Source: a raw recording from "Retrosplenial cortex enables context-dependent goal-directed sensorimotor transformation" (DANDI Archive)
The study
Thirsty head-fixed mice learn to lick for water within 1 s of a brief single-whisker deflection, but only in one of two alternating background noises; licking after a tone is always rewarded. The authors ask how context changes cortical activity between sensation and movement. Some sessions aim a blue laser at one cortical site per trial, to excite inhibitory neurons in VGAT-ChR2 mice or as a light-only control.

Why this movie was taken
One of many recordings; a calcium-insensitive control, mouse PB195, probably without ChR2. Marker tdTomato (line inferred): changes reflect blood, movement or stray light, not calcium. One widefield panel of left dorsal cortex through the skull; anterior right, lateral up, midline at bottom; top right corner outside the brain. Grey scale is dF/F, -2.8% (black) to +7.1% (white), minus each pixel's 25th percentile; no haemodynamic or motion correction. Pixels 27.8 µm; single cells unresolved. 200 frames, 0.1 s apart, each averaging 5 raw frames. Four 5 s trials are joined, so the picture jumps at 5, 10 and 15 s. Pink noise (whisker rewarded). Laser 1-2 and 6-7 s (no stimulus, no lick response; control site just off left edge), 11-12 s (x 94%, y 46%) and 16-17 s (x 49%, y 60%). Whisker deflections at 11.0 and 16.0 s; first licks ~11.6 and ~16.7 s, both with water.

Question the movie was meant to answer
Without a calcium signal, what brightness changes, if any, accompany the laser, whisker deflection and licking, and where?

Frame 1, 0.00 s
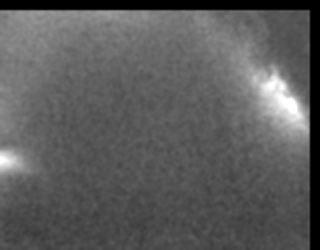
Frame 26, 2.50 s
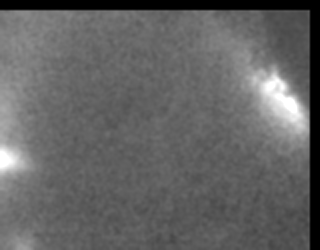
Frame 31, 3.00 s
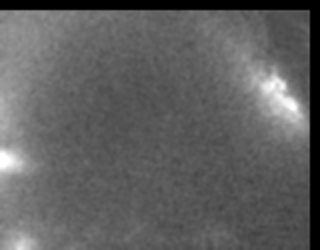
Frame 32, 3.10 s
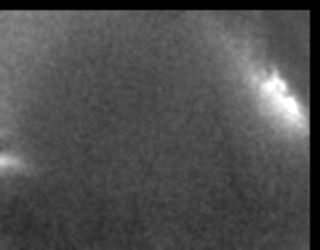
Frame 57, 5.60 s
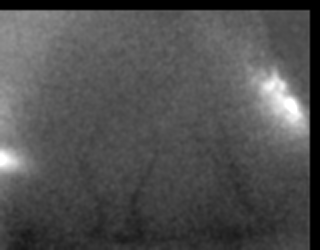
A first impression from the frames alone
The bright strip is probably the resting state, and the 25th-percentile baseline may place zero at the edge of the lick-related dark state. Seen: the strip looks dark from about 11.1 to 13.6 s and 16.1 to 18.4 s, roughly 50 of 200 frames, or about a quarter. It is bright at nearly all other times, including frame 1. Inference: if the 25th percentile was taken over this clip, zero falls near the boundary between the two states, so a quiet margin looks strongly raised. The real event would be a large loss during behaviour rather than spontaneous frontal brightness at rest. The swing spans the full display range of about 10%, against about 2.5% in central cortex. The same baseline in a calcium recording could make frontal activity before and after licking depend on how many frames contain licking.

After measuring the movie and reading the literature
Bright brain-edge strip is mostly a baseline effect
In a mouse whose fluorescent marker cannot report nerve-cell activity, a strip at the front-side edge of the brain looks steadily bright mainly because zero was set from a clip in which the strip was dark for about a quarter of the time; the largest real event is a dimming in trials in which the mouse licks.

Raw light and the whole-session percentile were not available, so absolute brightness at rest is untested. This mouse's red marker does not report calcium, so the strip cannot show spiking.

The excerpting and baseline produced most of the steady glow. The strip has two main states: about 4-5% in the two trials without licking, and the display floor in the two with licking. It is below -1% in 46 of 200 frames, so the 25th percentile lands on the steep flank. Choosing the 20th to 40th percentile moves the quiet strip from 6.9 to 1.1%; central cortex moves from 0.9 to 0.3%. A baseline from the quiet trials leaves +0.5%, a lower bound because 14% of values are clipped. Per-trial pre-stimulus zeroing gives +0.3 and +0.9% in quiet trials, -3.6 and -2.4% in lick trials. The reader's refutation test, as far as it could be run, does not refute the reading.

The dimming is real: 9 of 9 lick trials in 3 clips and 2 mice fall by at least 5%; 3 of 3 no-lick trials in those clips fall by no more than 0.3% within 1 s. The laser was on in those no-lick trials too, so it is not sufficient.

Several measurements narrow the claim. The fall starts before the first recorded lick, and in one no-stimulus lick trial just before the nominal trial time, so tongue contact is not its cause. The no-lick clip 286 shows brightenings up to 4.5% with nearly the same map, opposite sign (r = -0.77); one of its four trials therefore falls 3.5% without a lick. 286's near-zero level comes from its own percentile, so it cannot show that both clips share one resting level. 275 goes dark without a listed lick. In 345 the baseline swap works (4.8 to 0.1%), but 75% of quiet values are clipped. So 'loss rather than brightness' is too strong.

The cause is untested. Movement at the brain's edge, perhaps displacing blood, fits the speed and the texture change outside the brain. The mirrored midline brightening is strong here (r = -0.86) but weaker elsewhere and absent in 286 (+0.09). The nearest paper opened, a GFP study, names chewing and licking among the strongest drivers of brain movement.

The warning about calcium recordings does not carry over to the paper's evoked maps as worded: the clip percentile was added for display, and the authors used a session-wide 5th percentile and subtracted the 250 ms before each stimulus. What remains is the movement-like signal itself, which reaches frontal and retrosplenial sites in these controls. Its effect on calcium mice was not tested. Dependence on F0 choice is already in print. Verdict: mostly a display artefact, low novelty.

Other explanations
1. Truly raised frontal light at rest: not excluded in absolute terms (no raw light), but quiet variation is small beside the swing. About 10% for the plateau; the brief bouts are real.
2. Laser light or heating: 3 of 3 no-lick laser trials in 287/345 show no drop of more than 0.3%; drops occur with lasers at several sites including off-brain. About 2%.
3. Whisker-evoked cortical response: drops also occur in 2 tone lick trials and 1 no-stimulus lick trial (before its nominal time); 4 no-lick whisker trials in 286 fall no more than 1.2% below that clip's median, though one falls 3.5% from a bout. About 3%.
4. Haemodynamics as main cause of the drop: 2-4% in 0.1-0.2 s is fast for neurovascular coupling, but blood displaced by movement cannot be separated. About 25%.
5. Joins and drift: steps of 0.7-1.6% at 5, 10, 15 s, wrong times and too small.

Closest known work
Nearest: PMC12119086 (opened, passages): non-neuronal GFP signals in widefield and two-photon imaging; names chewing and licking (masseter) among the strongest drivers of brain movement. Same kind of likely cause; no anterolateral strip or percentile offset in the passages read.
PMC8032960 (opened, passages): choice of F0 method has a profound effect on interpretation of widefield results. Same principle; differs in sensor data and event detection.
PMC8285666 (opened, passages): related whisker-to-lick task with a tdTomato widefield control; some positive midline and frontal signals, negative visual cortex. Midline sign agrees here; edge loss not described in the passages read.
PMC13313688 (opened, passages): source paper, see above.
Left as new: only the size, place and early onset of the edge dimming in these controls.

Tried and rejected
'Fraction below zero' rejected as evidence: forced near 25% by the percentile (20-25% in all 6 clips). Lick contact as the cause: rejected, onset leads the first recorded lick in 9 of 9. Dark states only in lick trials: rejected, 275 is dark from 12.75, 17.1 and 21.45 s with no listed lick (unlisted licks or movement possible). Strip-midline mirror as a general rule: rejected, +0.09 in 286. Clip-specific masks for PB197: same lick-trial result, but more white clipping (99% in 345 quiet). Could not be run: raw or session baseline, displacement, licking calcium data.

